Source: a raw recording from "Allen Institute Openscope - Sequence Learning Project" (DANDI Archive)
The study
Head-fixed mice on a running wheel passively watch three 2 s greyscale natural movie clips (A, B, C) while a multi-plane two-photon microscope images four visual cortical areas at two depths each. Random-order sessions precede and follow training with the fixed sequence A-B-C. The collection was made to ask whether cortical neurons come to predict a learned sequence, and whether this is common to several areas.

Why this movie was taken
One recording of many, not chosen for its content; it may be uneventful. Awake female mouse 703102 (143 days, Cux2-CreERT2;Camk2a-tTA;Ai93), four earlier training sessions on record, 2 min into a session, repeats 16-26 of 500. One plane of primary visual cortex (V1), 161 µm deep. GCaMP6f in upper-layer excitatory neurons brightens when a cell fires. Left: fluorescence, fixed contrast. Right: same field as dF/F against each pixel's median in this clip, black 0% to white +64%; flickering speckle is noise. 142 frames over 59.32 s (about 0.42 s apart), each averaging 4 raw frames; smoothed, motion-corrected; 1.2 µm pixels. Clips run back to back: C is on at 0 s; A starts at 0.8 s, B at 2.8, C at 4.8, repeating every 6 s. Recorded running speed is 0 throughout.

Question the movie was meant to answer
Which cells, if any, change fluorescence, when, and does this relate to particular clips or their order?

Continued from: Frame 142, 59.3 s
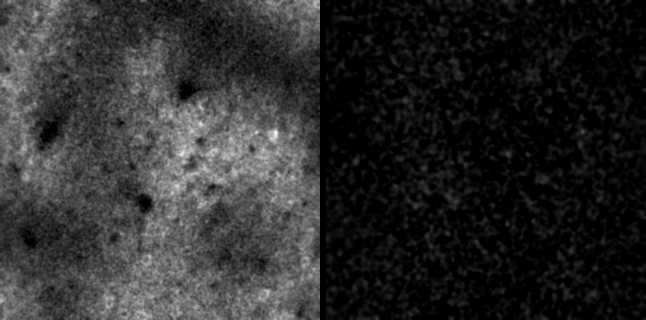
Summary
Layer 2/3 excitatory neurons receive visual and recurrent input and fire in short bursts. Calcium entering with each burst brightens GCaMP6f, which fades over several hundred milliseconds. A few somata are active at a time while most of the population stays near baseline, and the active set changes every 0.4-0.8 s, within clips as well as at their boundaries. Some bursts also raise calcium in dendrites.

These sets largely repeat every 6 s. Certain edge somata flare as C gives way to A, others fire about 1.2 s into A, one ensemble runs through B in order, and a vessel-side soma with partners fires late in C. What varies is gain: individual cells skip repeats, neuropil surges by up to 8% and many extra cells join at 30.3-32.0 s, and activity becomes sparser after about 42 s. The final images are almost silent, in early C.

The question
Yes, many cells are locked to particular moments of particular clips. One soma fires in all ten Bs, mainly 0.7-1.3 s after B begins, and its usual follower in at least nine. The vessel-side soma fires late in nine of ten Cs, missing only the one near 6.3 s. The edge A soma answers the first six As strongly, the seventh not at all, and the last three weakly or not clearly. Roughly forty of the ninety most active sites repeat their phase more than chance shifts of each cycle would allow. Population activity in one cycle, compared with the others, gives the time in the sequence to within 0.5 s in about 89% of images (about 17% by chance), including the sparse late cycles.

Content drive is the simplest account. In a random-order recording of the same mouse before training (another plane, while running), population patterns also matched at the same moment of the same clip even when the preceding clip differed (mean correlation about 0.21, against -0.02 for different clips). Order coding and prediction are not answered here, because the sequence never varied. In other work with gratings, layer 2/3 of V1 was more active when an expected element was omitted (PMC10849505), so omissions or swaps are the needed test.

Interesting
1. Timing is steadier than gain. Cells keep their phase while response size changes severalfold: the A cell falls from about 80-90% to 20% or less, and the B cell ranges from about 26% to 126%. Sparse episodes fixed in time but variable in gain are also reported across weeks in mouse V1 movie responses (PMC8397750); here the change takes seconds, without running. Arousal, eye position or adaptation could cause it. I am confident of the pattern, unsure of the cause. Pupil size, eye position and all eight planes over many repeats could separate these.

2. Dendritic calcium fades before somatic calcium. At 32.4-32.8 s it falls from about 26% to 7%, and at 39.5-40.0 s from about 28% to 7%, while each soma stays above 85%. Back-propagating spikes followed by faster clearance in thin processes would explain this. I am fairly confident of the order, less of the mechanism, since faint processes also sink into noise sooner. Faster imaging of single dendrites with somatic recording would test it.

3. Touching somata are sometimes active in turn. In the corner, the late-C soma peaks one image before its neighbour at 24.4-24.8 s and leads it again at 30.3-30.7 s; the late-A cell precedes its neighbour at 33.2 s; and a vessel-side pair alternates at 33.7-35.3 s. Shared input or connection is possible, but chance and signal spillover remain; confidence is low. Neuropil-corrected correlations against distance-matched pairs, then paired recording, would test it.

